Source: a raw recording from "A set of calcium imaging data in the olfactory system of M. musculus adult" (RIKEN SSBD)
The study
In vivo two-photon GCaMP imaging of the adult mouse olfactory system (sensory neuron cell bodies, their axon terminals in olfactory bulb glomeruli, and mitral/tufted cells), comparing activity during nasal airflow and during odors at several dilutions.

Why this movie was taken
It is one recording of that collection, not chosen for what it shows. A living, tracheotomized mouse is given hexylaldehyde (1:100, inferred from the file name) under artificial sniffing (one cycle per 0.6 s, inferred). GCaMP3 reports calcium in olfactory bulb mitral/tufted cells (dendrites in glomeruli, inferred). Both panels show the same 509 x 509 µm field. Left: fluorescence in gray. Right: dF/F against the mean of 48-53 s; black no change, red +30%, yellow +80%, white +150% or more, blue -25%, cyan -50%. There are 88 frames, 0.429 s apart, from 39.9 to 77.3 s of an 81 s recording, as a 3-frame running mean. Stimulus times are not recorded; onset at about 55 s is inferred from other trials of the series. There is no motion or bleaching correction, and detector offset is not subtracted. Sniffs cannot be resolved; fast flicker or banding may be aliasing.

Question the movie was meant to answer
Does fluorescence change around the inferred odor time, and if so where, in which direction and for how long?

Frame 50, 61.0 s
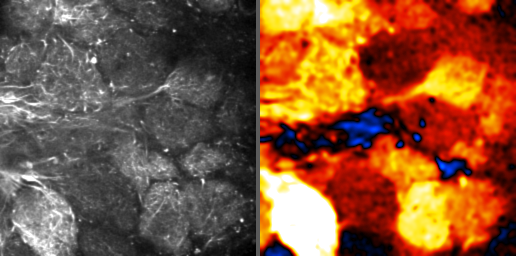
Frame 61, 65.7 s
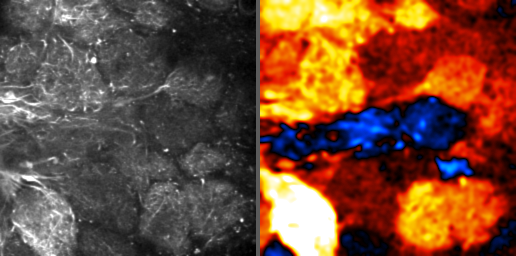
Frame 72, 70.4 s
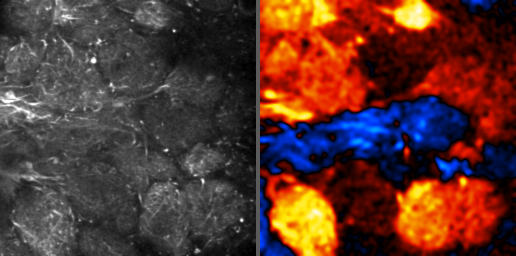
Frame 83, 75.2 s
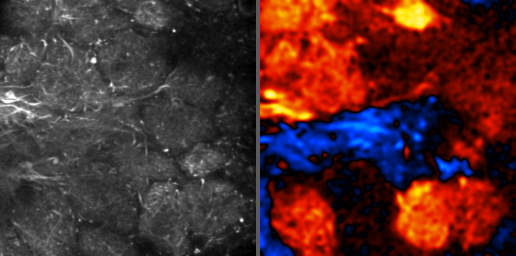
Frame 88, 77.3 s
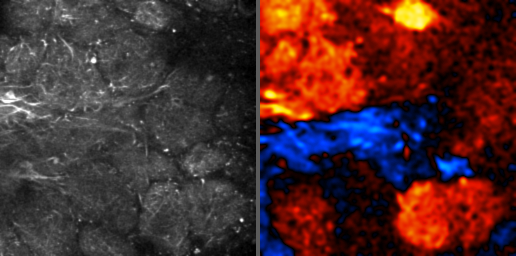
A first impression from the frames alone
Opposite-sign network turn at 67-68.7 s. Seen: within about 1.5 s some glomeruli fall while others brighten. The right member of the lower-right pair nearly catches up with the left, and the dim glomerulus reaches its highest level while the lower-left one comes back within scale. Several of these rises fade by about 70.4 s. The notes report the same event in a repeat trial. Inference: odor offset releasing lateral inhibition, with the strongest glomerulus possibly restraining its dim neighbour. A flow or pressure change at valve closure is an alternative.

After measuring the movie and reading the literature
A few glomeruli brighten as smell ends
About 12 seconds after a mouse's smell response began, probably as the odor was switched off, 7 of 18 measured patches of its smell center dimmed abruptly while 3 briefly brightened, in both of two trials.

First the limits. There is no valve trace, no odor of other duration and no clean-air switch, so neither offset nor any inhibitory mechanism is tested. All counts come from one mouse, one field and two trials, with 18 hand-placed ROIs.

What is seen: mitral and tufted dendrites respond to hexylaldehyde from about 55.2 s, and about 12 s later the map changes abruptly, at 67.0-67.4 s in both trials. With a strict criterion, 7 of 18 ROIs fall and 3 of 18 rise in both trials; the same rise test fires 1 to 2 times in 108 at other moments. The strongest glomerulus, at lower left, drops from about +300% to +135%. The right member of the lower-right pair jumps from +72% to +102% (replicate +68% to +89%), its partner rises a little later, and the bright tuft returns to baseline. The signed maps of the two trials correlate at 0.99.

Could processing have made this? Motion is at most 0.15 pixel and saturation negligible. The movie is a 3-frame mean and aliases the sniffs into a 1.5 s ripple that is in phase in both trials, so exact latencies are not secure. Simulated ripple, stopping or continuing, produced no upward step in any of the three risers at any phase.

What fails: the dim glomerulus reaches its maximum here but not in the replicate (step +0.011, inside its control range). The small upper-left glomerulus also rises in one trial only, and the extreme upper-left corner is marginal. The proposal that the strongest glomerulus restrains its dim neighbor is therefore not supported; the rise also lacks a gradient from the shared border.

Odor ending is the best reading of the event, because the change is abrupt and the ripple, matching the calculated 1.52 s beat of the sniffs, shrinks afterward in strongly driven glomeruli. Why three ROIs rise is open. Release of inhibition fits and is suggested for published OFF responses, yet two of the risers were excited rather than suppressed, and other work finds suppression mostly already in the glutamate input. Washout through a glomerulus's best concentration fits too, and a pressure change cannot be excluded.

The source paper was not found. The nearest opened paper, PMC13066794, already reports anticorrelated ON and OFF responses in mouse mitral/tufted glomeruli. What remains is narrow: two already excited glomeruli rise again as the odor ends, only one beyond its recent peaks. This is a repeatable new case of a known kind. Varying odor duration, switching clean air and imaging sensory axons would decide the cause.

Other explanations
1) Falling concentration passing back through a glomerulus's best range: about 25%. For: the right member's rise is brief and then falls (3 frames after averaging); increasing-then-decreasing glomeruli are common. Against: no decisive evidence. 2) Flow or pressure change at valve closure: about 15%. For: no valve trace. Against: does not by itself explain the falls; untestable here. 3) Receptor-level recovery from inhibition or adaptation: about 10%; untestable, only mitral/tufted signals imaged. 4) Aliased sniff ripple with the 3-frame mean: under 5%. In simulation over all phases, ripple stopping or continuing at unchanged mean gives at most -0.02 (right), -0.13 (left), -0.03 (tuft), against observed +0.24 to +0.30, +0.16 to +0.17, +0.15 to +0.17. The simulation assumes mean level does not change as ripple stops. 5) Motion, focus, saturation, bleaching: under 2%.

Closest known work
Nearest: PMC13066794 (opened): two-photon imaging of mitral/tufted dendrites in glomeruli of awake mice, distinct and anticorrelated ON and OFF responses to 5 s odors, release of inhibition suggested. Same: glomerular change of opposite sign at odor end, same cell class. Differs: GCaMP6f, awake, other odors. Left as new: only that 2 of the 3 robust risers here were also excited during the odor; passages read stress distinct ON and OFF ensembles, but I did not read the whole paper. PMC3578271 (opened): OFF juxtaglomerular neurons, latency follows odor duration; other cells and dyes. PMC11908152 (opened): nearly half of mitral/tufted glomeruli increase then decrease with concentration; not about offset in the passages read. PMC8059884 (opened): diverse glutamate and calcium dynamics, little evidence for lateral suppression. PMC3610170 (opened): apparent offset responses in awake mice from sniff bursts; sniffing here is artificial (inferred). PMC8127944 (opened): excludes plume offset from its tracking analysis. PMC5719977 (opened): no match for offset terms.

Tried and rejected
Linear extrapolation exaggerates rises in curved traces (elongated glomerulus z +10 and +9, raw +0.05 and -0.03); its rise also fails the strictest margin. My first estimate of the ripple period by eye, 1.3 s, was wrong: fits give about 1.5 s. My earlier wording that rising glomeruli give a larger response than before holds for 1, not 2. Undoing the running mean is regularized and inexact per frame. Raster position as cause of latency was rejected: the pair lie at nearly the same height. The glomerulus at top x155,y15 drifts upward in this movie but its step is within its control range. One failed control was redone. ROIs were placed by hand after seeing the movie; the control-window rate (1 to 2 of 108) limits but does not remove selection.

